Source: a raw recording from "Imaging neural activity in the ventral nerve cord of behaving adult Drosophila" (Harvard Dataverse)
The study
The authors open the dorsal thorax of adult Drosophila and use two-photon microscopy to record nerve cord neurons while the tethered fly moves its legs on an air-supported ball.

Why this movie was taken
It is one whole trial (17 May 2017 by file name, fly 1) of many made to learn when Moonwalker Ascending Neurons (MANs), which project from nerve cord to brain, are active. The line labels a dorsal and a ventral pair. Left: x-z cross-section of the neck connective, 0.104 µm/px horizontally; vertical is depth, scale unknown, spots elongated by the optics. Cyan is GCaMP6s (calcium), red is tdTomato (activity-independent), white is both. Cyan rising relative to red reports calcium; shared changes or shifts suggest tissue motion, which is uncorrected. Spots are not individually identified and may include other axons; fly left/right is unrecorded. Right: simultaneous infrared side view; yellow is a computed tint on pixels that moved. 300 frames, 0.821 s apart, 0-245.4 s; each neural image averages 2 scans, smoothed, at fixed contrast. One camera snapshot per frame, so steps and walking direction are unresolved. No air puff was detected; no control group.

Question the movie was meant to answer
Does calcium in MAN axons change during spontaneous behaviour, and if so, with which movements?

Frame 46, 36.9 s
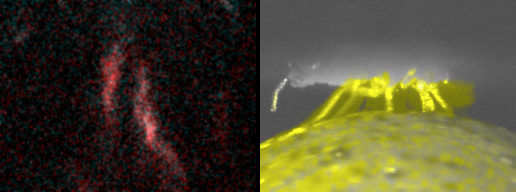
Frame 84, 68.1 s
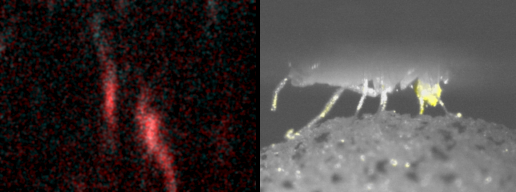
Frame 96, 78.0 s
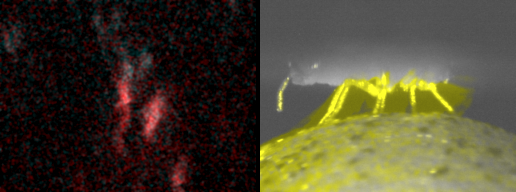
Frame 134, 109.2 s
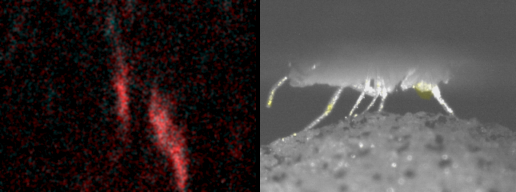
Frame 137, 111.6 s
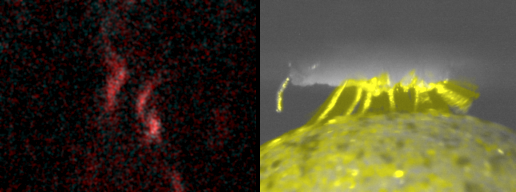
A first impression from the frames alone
A fainter, deeper, roughly paired set of spots has a different reporter balance from the main axons. When the main profiles move shallower (34.5, 153.5, 212.6, 216.7 s), fainter spots appear beneath them, partly repeating their paired, offset layout. At 153.5 s the main axons are strongly tdTomato-dominated but the spots are balanced or GCaMP-rich, so simple displacement of the same uniform axons is not an adequate description. At 197.0 and 212.6 s, when the main axons are GCaMP-rich, deep spots are GCaMP-rich too. The line labels a dorsal and a ventral MAN pair, so these could be the second pair; they could also be other axons, other parts of the same axons, or an optical effect of depth. Identity is a guess.

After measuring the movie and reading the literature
Fainter deep spots are a mixed set
When a fly's neck tissue shifts, faint spots appear beneath the two main labelled nerve fibres; the upper left one keeps nearly the same colour whatever the main fibres do while the lower left one brightens with them, so the spots do not behave as one second pair of neurons, and what they are remains unknown.

No test here can identify the spots: that needs a resting z-stack traced to cell bodies, and a fly lacking one reporter. What follows concerns behaviour of signals in one fly.

The faint deep spots are real. They keep fixed offsets from the two main axons after alignment and appear while the ball is still, so averaging moving axons did not make them. Alignment and averaging could sharpen a layout, but single frames show it too.

They do not behave alike. The upper left spot, d1L, is greener relative to red than the main left axon in 18 of 20 still frames, and greener in absolute terms in 10 of 12 low-calcium frames, which a blurred copy would not be. Its balance does not rise with dMAN calcium: by bout it is 0.48, 0.48, 0.50 and 0.45 while the main left axon ranges from 0.19 to 0.42. With a local background it even falls (rho -0.57, p 0.008); with a distant background the slope is -0.02, so haze from the active axons probably causes the fall. The other trial of this fly also shows no relation for d1L (rho 0.12, 38 frames). Its right partner d1R is less clear and rises somewhat with the main pair there (0.55 to 0.66).

The lower left spot, d2L, does follow the main axons (rho 0.74, 18 still frames in 4 bouts), which shows the method can detect change at that depth. It and d2M are the GCaMP-rich spots of 197.0 and 212.6 s; d1 gives the neutral spots of 153.5 s. The first reader joined the two. d2L could be a second cut through dMAN axons, but it is greener than the main left axon in 15 of 18 frames with local background (10 of 19 with distant), so another co-active axon, including ventral MANs, stays possible. Red-only spots at similar depth show that depth alone does not set colour.

In this trial d1L vanishes when the main pair sits 21-30 pixels deeper, though still in view (13 frames), suggesting that the cut plane changes. In the other trial it dims without vanishing, so this is not general. Flies 2 and 5 have deeper profiles too, with different layouts.

The source paper reports dorsal and ventral pairs and analyses only the dorsal. What is left is a practical caution: a region drifting onto d1L would change ratio without a change in dMAN calcium. Evidence is one fly, two trials, few bouts.

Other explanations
1. Blur, scan averaging or reflection of the main profiles. Unlikely for d1L (about 0.05): it has more green than mainL in 10 of 12 low-calcium still frames and than mainR in 8 of 12, it persists with the ball still, and its spacing to d1R (50 across, 39 down) differs from the main pair (34, 20). The 2 and 4 exceptions are mostly at larger offsets, where d1L fades (inference). Not excluded for d2L and d2M, which follow the main pair.
2. Depth-dependent colour loss. Not sufficient: redL and d2L lie at almost the same depth as d2R yet differ from it (0.12, 0.28, 0.43 in the same 7 low frames).
3. Vertical shift alone. Insufficient for d1L in this trial (0 signal in 13 still deep frames while in view). Against my reading: in trial 1620 d1L dims but remains at every offset (G 0.232, 0.164, 0.080, 0.127), so plane change is not general. d2 could simply enter at the lower edge.
4. d1 is the ventral MAN pair with steady calcium: about 0.15, untested.
5. d2L/d2M are ventral MANs active with the dorsal pair: about 0.25, untested. For: lower profiles in fly 5 (0.33 to 0.42 and 0.44; residual r 0.32) and fly 2 (0.23 to 0.39; r 0.53) rise partly with the upper pair. Those may include overlap or shared motion.
6. Display scaling. Clipping at the top in the main ROI is small (1.1 percent red, 0.03 percent green) and no d1L pixels are at zero; redL has 19 percent zero green pixels, so its fraction is approximate.

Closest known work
PMC6197219 (opened, passages) is nearest: same line, preparation and dataset; it names dorsal and ventral pairs and analyses only the dorsal. Left as new: a measured separation, in one fly, of deep spots that follow dMAN calcium from one that does not. PMC10076225 (opened, passages): coronal imaging of ascending axons including MANs; AxoID lets users discard wrong detections and fuse one axon detected as two, the same practical issue; no MAN deep-spot analysis found. PMC9518861 (search result only, not opened): two-channel motion correction. PMC12222017 (search result only, not opened): ascending-neuron connectome.

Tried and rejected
First-draft claim '8 of 8 frames' for d1L green above mainL: withdrawn, since ROI handling was unequal; fixed ROIs give 10 of 12. First-draft wording that d1 is static in both spots: narrowed to d1L. First-draft likelihood for d2 as the same axons: lowered from 0.6 to 0.45. A a check correlation of d1L with main (rho -0.70, p 0.002), omitted before, is reproduced with a local ring and lost with distant background. Peak-seeking d2L correlation was rho 0.46, p 0.07; fixed ROIs give 0.74. redR unclear (slope 0.47, p 0.15): a neutral spot adjoins it. Ghost, depth-colour and vertical-shift accounts tested as in rivals. Papers on tracheal autofluorescence: two searches, no usable comparison found.

